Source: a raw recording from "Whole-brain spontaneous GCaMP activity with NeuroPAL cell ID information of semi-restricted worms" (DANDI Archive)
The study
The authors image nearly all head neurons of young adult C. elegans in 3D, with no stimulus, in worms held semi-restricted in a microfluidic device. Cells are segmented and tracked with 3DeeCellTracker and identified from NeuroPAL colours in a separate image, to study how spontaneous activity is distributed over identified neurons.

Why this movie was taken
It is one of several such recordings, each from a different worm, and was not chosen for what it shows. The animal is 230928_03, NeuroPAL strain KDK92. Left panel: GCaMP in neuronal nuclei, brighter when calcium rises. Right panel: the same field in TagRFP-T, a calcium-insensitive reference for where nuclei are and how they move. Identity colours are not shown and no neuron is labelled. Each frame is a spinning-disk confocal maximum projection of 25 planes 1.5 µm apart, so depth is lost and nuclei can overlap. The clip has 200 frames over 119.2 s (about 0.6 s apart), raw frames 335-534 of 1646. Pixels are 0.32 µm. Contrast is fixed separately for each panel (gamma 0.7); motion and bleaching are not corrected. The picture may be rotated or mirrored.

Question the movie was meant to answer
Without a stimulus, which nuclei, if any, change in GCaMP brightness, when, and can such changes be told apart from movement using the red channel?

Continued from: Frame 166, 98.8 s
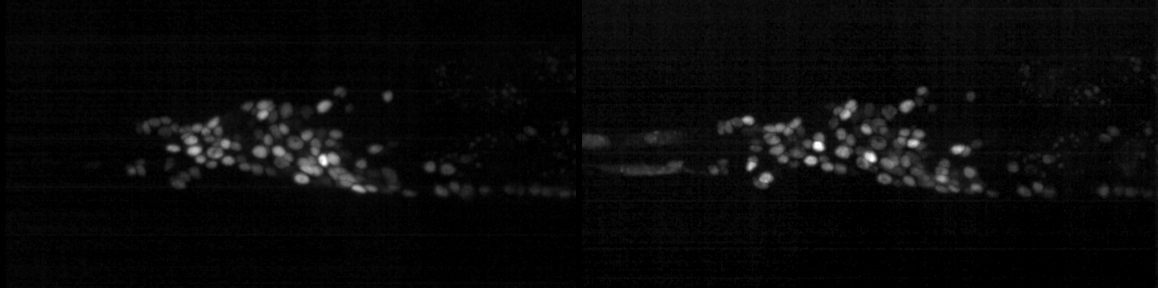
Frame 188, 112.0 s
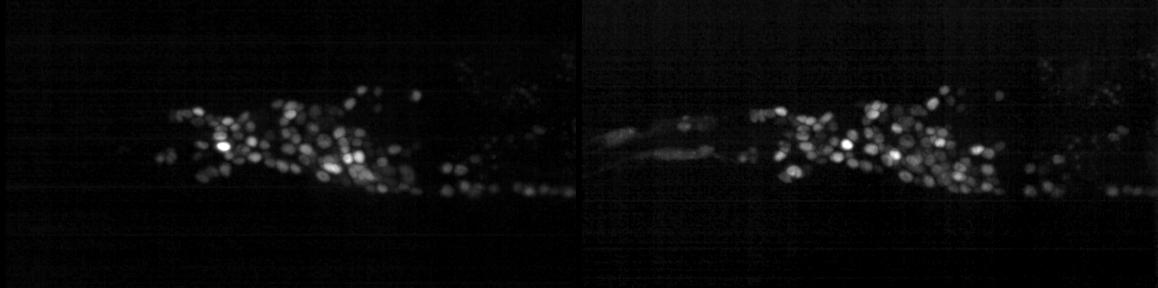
An anterior neuron takes over as the brightest in the network. It climbs from 98.8 s and reaches the top of the display range by about 103 s, staying there to 112.0 s. Its TagRFP-T rises only slightly, so sustained depolarization is likely. The large ring-shaped neuron just behind it fades by about 102 s, as it did when this anterior neuron rose between 21 and 28 s. This may be a repeated opposing pairing, although direct inhibition is only a guess. A second anterior neuron, at the dorsal front of the ganglion, rises about fourfold between 103 and 108 s with steady TagRFP-T. The ventral-half leader dims by about a quarter, but its TagRFP-T falls as much, so a calcium loss is not shown; its rear neighbour gains. The ventral-edge neuron fades away, and the central and dorsal rear neurons lose about half of what remained.

The head extends about 3 to 4 µm by 103.0 s, then the anterior ganglia retract 11 to 12 µm and the dorsal rear neuron about 9 µm by 107.8 s, while the cord moves only about 1 µm. The tissue ahead bows, again suggesting muscle shortening. The anterior rise precedes this retraction, and head shortening does not require high calcium in the central and dorsal rear neurons.

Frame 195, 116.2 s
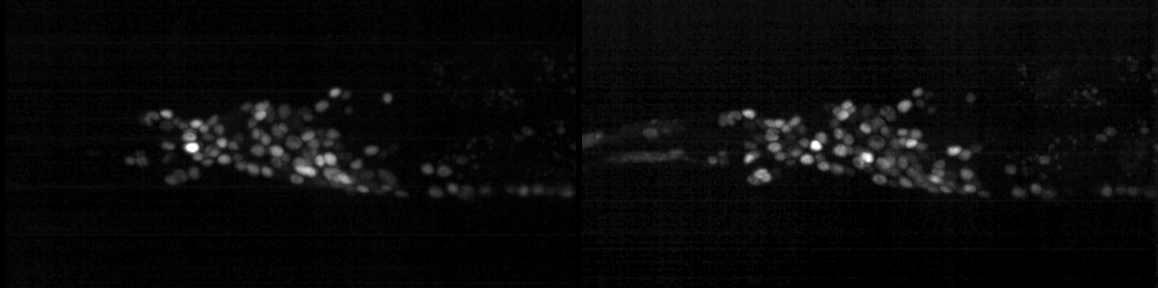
The network holds its anterior-led state while the worm extends its head again, but a small dorsal neuron is joining in. The leading anterior neuron stays at the top of the display range through rest and movement, so it is probably still strongly depolarized, although saturation would hide modest changes. The small partner behind the dorsal rear neuron nearly doubles its GCaMP with steady TagRFP-T and is now the brighter of the two; its rise starts while the head is still. This is the cell that was active near 65 s, when the dorsal rear neuron dipped. In the rear ventral half of the ganglia, the bright neurons that had led earlier weaken, mostly between 113.8 and 115.0 s, before the fast advance. Repolarization is likely, though separating nuclei reduce overlap there.

The head is almost still until 113.8 s, then advances, fastest between 115.0 and 115.6 s. The anterior ganglion moves about 10 µm, the dorsal rear neuron about 9 µm and the ventral cord only about 3 µm, so the head mainly lengthens behind the ganglia. Because the anterior neuron has now stayed bright through both retraction and extension, its activity does not simply track either movement. The central and dorsal rear neurons show no recovery.

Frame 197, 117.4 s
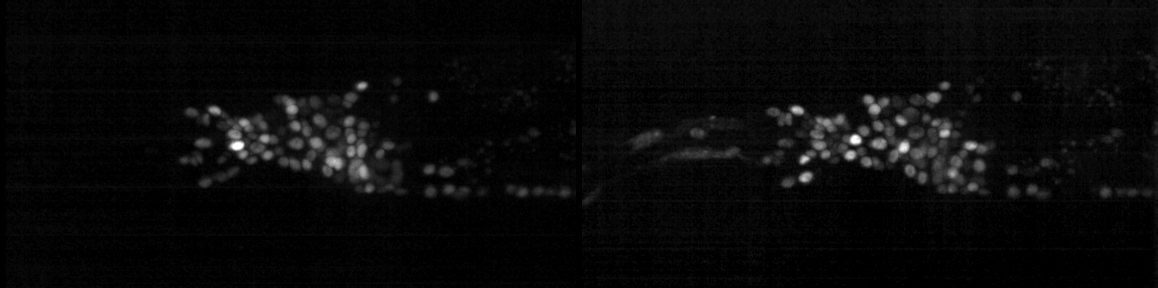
The worm reverses its movement within 0.6 s and retracts its head, and a small neuron begins gaining calcium as it does. The leading anterior neuron moves back about 6 µm and then 8 µm, so the retraction is speeding up. Over the same 1.2 s the dorsal rear neuron shifts about 9 µm and the ventral cord hardly at all. Rear ventral nuclei crowd and tissue ahead bows, again fitting shortening by body-wall muscle. However, an isolated dorsal nucleus behind the ganglia also retreats about 15 µm, so compression is not uniform; tissue layers probably slide past one another, or the head rolls or bends.

The anterior leader stays at the top of the display range through this rapid reversal, further weakening a direct link to movement direction. The neuron between the dorsal cluster and the central neuron, which rose with the retraction near 57 s, steps up by almost half in the second 0.6 s with no TagRFP-T gain. The small partner behind the dorsal rear neuron stays bright. The bright ventral-half nuclei look weaker, but they turn and change overlap, so a calcium fall is uncertain. The central and dorsal rear neurons show no recovery, although nuclear GCaMP may lag so fast a movement.

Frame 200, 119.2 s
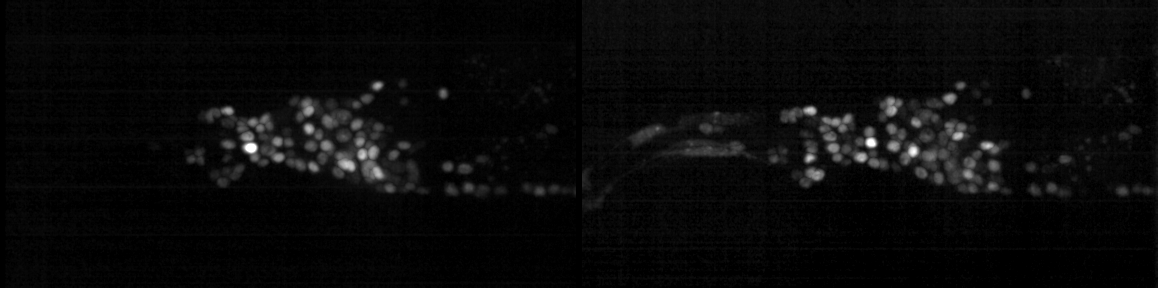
The worm's retraction slows and stops while its anterior-led state persists and one small neuron switches on. The leading anterior neuron moves back about 2 to 3 µm in each of the first two 0.6 s steps, then edges forward slightly. The dorsal rear neuron retreats about 5 µm in all, and the ventral cord, nearly still in the previous interval, now moves back about 5 to 6 µm. The head is therefore no longer shortening; the body probably slides back after the initial muscle compression. The isolated dorsal nucleus, which jumped earlier, now moves only about 3 µm, so dorsal tissue may have led and ventral tissue caught up, as in a bend or roll.

The anterior leader remains at the top of the display range, so sustained depolarization through the stop is likely, although saturation hides modest changes. The neuron between the dorsal cluster and the central one keeps climbing to more than twice its level before the retraction, with flat TagRFP-T, so a real depolarization is likely. Its only other large rise also accompanied a retraction, though several retractions passed without one. The partner behind the dorsal rear neuron stays bright. The ventral-half neurons stay moderately bright, so the weakening suspected at 117.4 s gains little support. The central and dorsal rear neurons still show no recovery.

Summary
Head neurons in this worm shift calcium between sets of cells without a stimulus, while muscle probably drives repeated head shortening and lengthening. A central neuron (first described as ventral) and a dorsal rear neuron are brightest at 0 s and fade from about 12 s, to half by 16 to 17 s. The central neuron returns from about 32 to 36 s and the dorsal rear neuron from about 38 to 49 s. Both are mostly high until about 88 s, apart from a dorsal rear dip near 65 s, then fade to half by 94 to 95 s. Each loss is preceded by a rise in the same ventral-edge neuron and followed by the same anterior neuron, which leads from about 103 s to the end.

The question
The movie answers it partly. Yes, several nuclei change: central (half down 16 s, half up 34 s, half down 95 s), dorsal rear (17, 45 and 94 s), anterior (half up 23 and 101 s), ventral edge (half up about 11.5 and 90 to 92 s), and a small neuron between the dorsal cluster and the central one (rising 55–64 s and from 117 s). TagRFP-T separates these from movement: it varies by up to about a third in these nuclei while GCaMP changes two- to several-fold, and parts of the changes occur with the head nearly still. The nucleus brightest in TagRFP-T shows how movement alone looks: its GCaMP stays low and nearly flat through every retraction. The red channel cannot settle small changes in the crowded ventral ganglion, where nuclei overlap, nor changes hidden by display saturation. Cell identity and a link to behaviour remain unanswered.

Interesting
1. The switch replays in order. The ventral-edge neuron rises, the central and dorsal rear neurons fall 3 to 5 s later, mid-rear and ventral-half neurons rise, and the anterior neuron is half up 9 to 12 s after the first step. This could be one transition between opposing network states, such as the forward and backward command states described in immobilized worms (PMC6624016). I am fairly sure of the order but not its meaning, and not every cell repeats: a lone anterior neuron flares only the first time. Ratio traces from all 1646 raw frames with NeuroPAL identities would test it; silencing the first cell would test whether it triggers the rest.

2. The central and dorsal rear neurons fall within about a second of each other, but the dorsal rear one returns about 11 s later. The neuron just behind the central one tracks it both ways. They may share an off-signal yet have separate on-signals or thresholds. Confidence is low to moderate, from one return. Measuring lags across worms, then activating one cell optogenetically, would test this.

3. High calcium in each leading neuron outlasts individual retractions and extensions (52–59 s, 112–119 s), so leaders may encode a longer state. The small neuron between the dorsal cluster and the central one differs: both its large rises accompany retractions, yet other retractions leave it silent. It may mark one kind of retraction, or that may be chance with two events. Regressing unsaturated ratio traces on head length and velocity, ideally with muscle calcium imaged too, would test it.

